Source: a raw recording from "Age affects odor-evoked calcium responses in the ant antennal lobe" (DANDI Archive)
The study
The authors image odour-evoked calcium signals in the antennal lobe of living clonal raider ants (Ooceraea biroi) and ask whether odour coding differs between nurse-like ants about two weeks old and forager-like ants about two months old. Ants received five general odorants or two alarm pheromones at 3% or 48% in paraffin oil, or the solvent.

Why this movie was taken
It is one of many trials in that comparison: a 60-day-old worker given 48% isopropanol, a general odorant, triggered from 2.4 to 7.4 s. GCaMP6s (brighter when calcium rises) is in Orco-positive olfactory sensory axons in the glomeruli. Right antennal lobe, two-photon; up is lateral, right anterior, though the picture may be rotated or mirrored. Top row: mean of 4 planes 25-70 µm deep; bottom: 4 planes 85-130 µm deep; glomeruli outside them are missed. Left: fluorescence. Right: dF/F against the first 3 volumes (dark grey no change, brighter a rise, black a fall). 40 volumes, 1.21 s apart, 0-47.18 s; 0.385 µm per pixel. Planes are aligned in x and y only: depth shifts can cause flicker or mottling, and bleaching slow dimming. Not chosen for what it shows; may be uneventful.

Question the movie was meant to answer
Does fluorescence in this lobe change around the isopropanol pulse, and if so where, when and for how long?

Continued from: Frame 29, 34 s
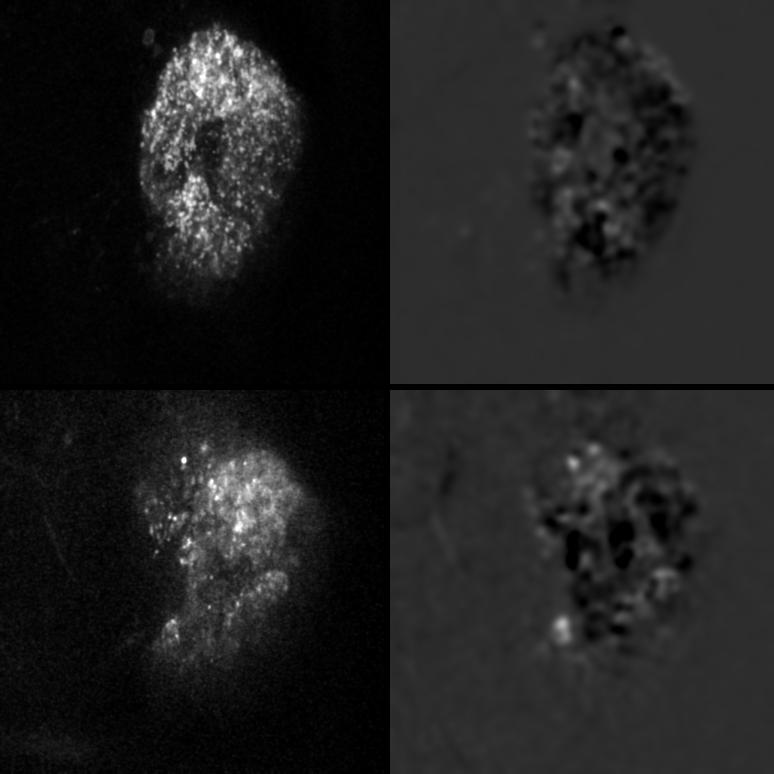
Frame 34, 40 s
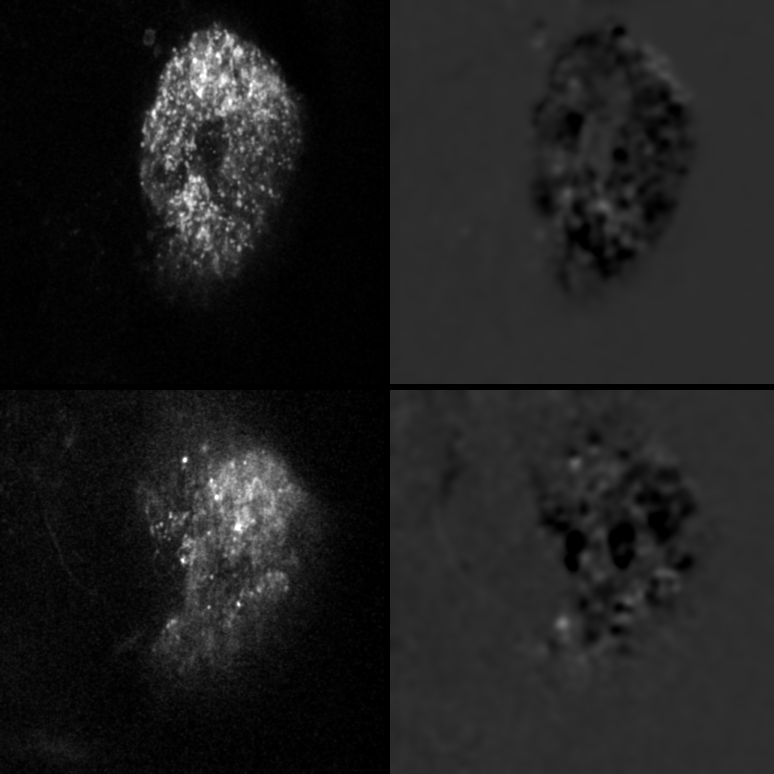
The lobe rocks around its displaced position rather than making another large excursion. In the deeper lobe, the lateral-posterior puncta, the medial-posterior spot and the anterior-medial arch all dim at 35 s, recover by 38 s and dim again through 40 s. By then the medial punctum is visible again, as in the earlier partial returns.

The medial-posterior spot now cycles with the others, which further favours a glomerular border moving through the planes over spontaneous calcium entry. The rebound at 38 s also argues against bleaching as the main cause of the dimming, although both depths have slowly lost about a tenth of their signal since the start, as bleaching would produce.

Unlike at 18 s, the deep mid-lobe losses hardly recover, at 25 to 30% below baseline, and shallow losses spread at 36 and 40 s. The lobe is therefore probably tilting or deforming, with its middle lastingly out of register. This rocking, long after isopropanol, does not look like odour input.

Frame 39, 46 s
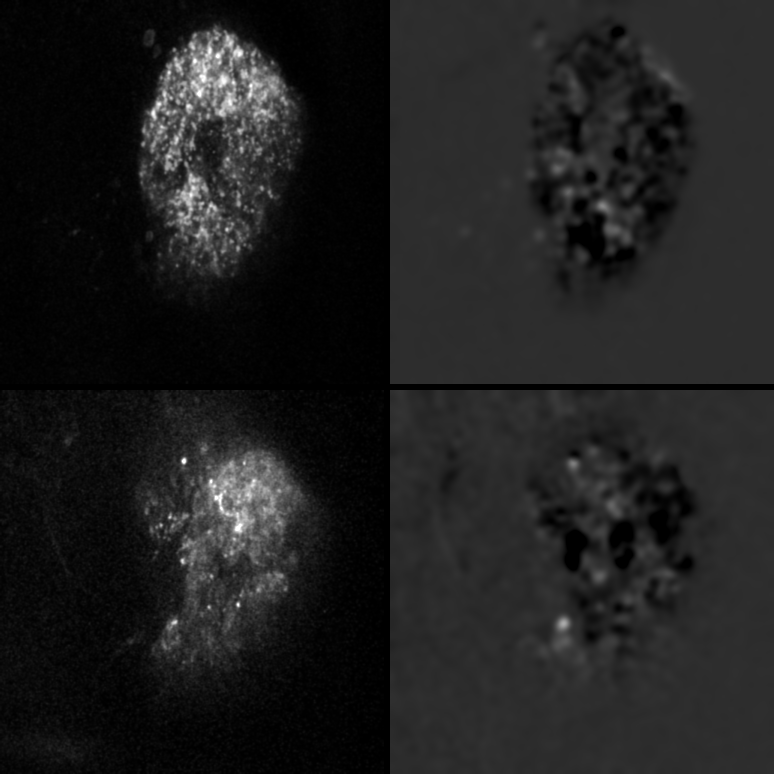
The lobe keeps rocking about its displaced position, and shallow and deep terminals do not move as one block. Both depths show stronger mottling at 41 s and ease at 42 s. By 46 s the shallow medial loss is deep again, while the deep lateral-posterior puncta, which peaked at 45 s, have dimmed. A curved, beaded line, probably an axon branch newly in the planes, stands out among the deep lateral terminals at 46 s. The two mid-lobe losses barely change, so that tissue remains out of register.

The medial-posterior spot holds its gain through the 42 s dip, climbs to a peak of about 75 to 80% at 44 to 45 s and then fades, so it follows the other sites less closely than I said at 40 s. Spontaneous calcium entry remains possible, but the gain centres on one punctum beside a partial ring, which better fits a shifting glomerular border.

Nearly 40 s after isopropanol, nothing here looks odour-driven. The fibres outside the lobe that lit up during the pulse have stayed quiet through every later displacement, which strengthens the view that their signal was tied to the pulse.

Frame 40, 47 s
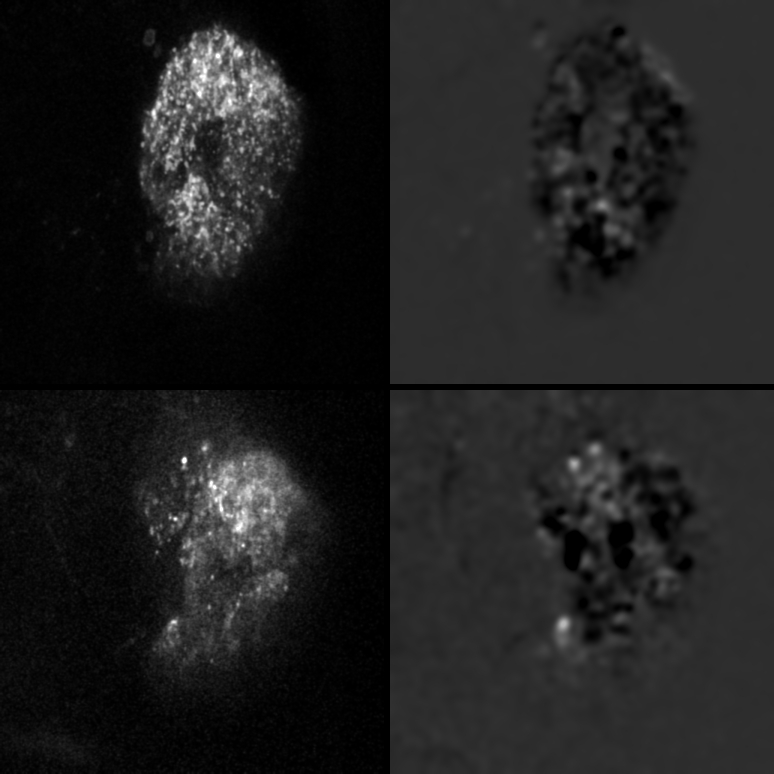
The lobe makes one more swing toward its displaced position, mostly at depth. In this single step both lateral-posterior puncta of the deeper lobe brighten together and the medial punctum disappears, the combination seen at 16, 22 and 33 s. The curved, beaded line among the lateral terminals breaks up, as expected of an axon branch crossing the planes. The medial-posterior gain becomes elongated beside a clearer partial ring, which again fits a glomerular border better than calcium entry. The mid-lobe losses persist, while the shallow medial loss eases slightly, so the two depths still deform differently.

Across the trial, the clearest pulse-related signal lay outside the lobe, in fibres that brightened from about 2.4 s, peaked near 5 to 6 s and faded by about 20 s without recurring. Inside it, most change was displacement that returned repeatedly. Two glomerulus-sized patches rose during the pulse more than later movement explains: a shallow lateral-posterior one from 4 to 10 s, and a deep one just lateral to the anterior-medial candidate from 6 to about 16 s. They are possible weak responses, not proven ones. Other glomeruli may be masked by movement or lie outside the planes.

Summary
Olfactory sensory axons carry spikes from the antenna into glomeruli. Spikes let calcium into their endings, and GCaMP6s reports it. At 0 s these terminals were at rest, showing only fine mottling. From about 2.4 s, thin fibres lateral and posterior to the lobe lit up. The shallow ones peaked near 6 s at about ten times their starting contrast, the deep ones at 4 to 5 s, and both faded smoothly to near their starting level by about 20 s. They ignored the lobe's later movements, so this is most likely calcium.

Inside the lobe, gains and losses appeared together from 5 s as the puncta rearranged, best explained by the brain shifting in depth. At 11 s the deeper lobe swung the other way and two lateral-posterior puncta left the planes. Displaced patterns like that at 6 s recurred at 16, 22, 33-34 and 47 s, without odour. Deep mid-lobe losses grew gradually from about 13 s, to 30 to 40% by the end, against about 10% across the lobe.

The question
Yes, fluorescence changes around the pulse, but a glomerular response to isopropanol is only probable at best. The clearest change is in the outside fibres. Within the lobe, a shallow lateral-posterior patch about 8 µm across rose about 20% at 4 s, stayed near 30% from 5 to 10 s and halved at 11 s. A deep patch just lateral to the anterior-medial candidate gained 25 to 32% from 6 to 16 s, even as the lobe reversed at 11 s, then halved at 18 s. Both exceeded what later movements predict, but movement still contributes. The rounded anterior-medial candidate, strongest at 6 s, became a rim and followed the movement. The deep lateral-posterior puncta and the shallow mottling are mainly displacement. Responses hidden by movement or in unsampled glomeruli cannot be excluded.

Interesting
1. The outside fibres are unidentified. Similar transients, with variable onset, appear in other recordings of this ant given isopropanol or ethylpyrazine and in another ant given isopropanol, so they are not specific to isopropanol (calcium rise: moderate confidence; cause: low). Airflow, odour in general or the ant's own movement could drive them. Solvent and no-flow trials with the antennae filmed, plus tracing of the fibres, would test this.

2. The two patches may be weak glomerular responses (low confidence). In a second isopropanol trial in this ant the shallow site gained 20 to 25% from about 7 s, and with ethylpyrazine it showed no sustained rise, but the lobe also moved differently there. A calcium-insensitive label with finely spaced planes and three-dimensional registration would decide.

3. A medial-posterior deep spot gained late, by up to about 80% at 33 to 34 and 44 to 45 s. A glomerular border entering the planes is likeliest; spontaneous activity is possible (low confidence). The same site also brightened late in the ethylpyrazine trial, with the lateral-posterior puncta, which favours tilt. The same two-label imaging with spikes blocked would distinguish them.

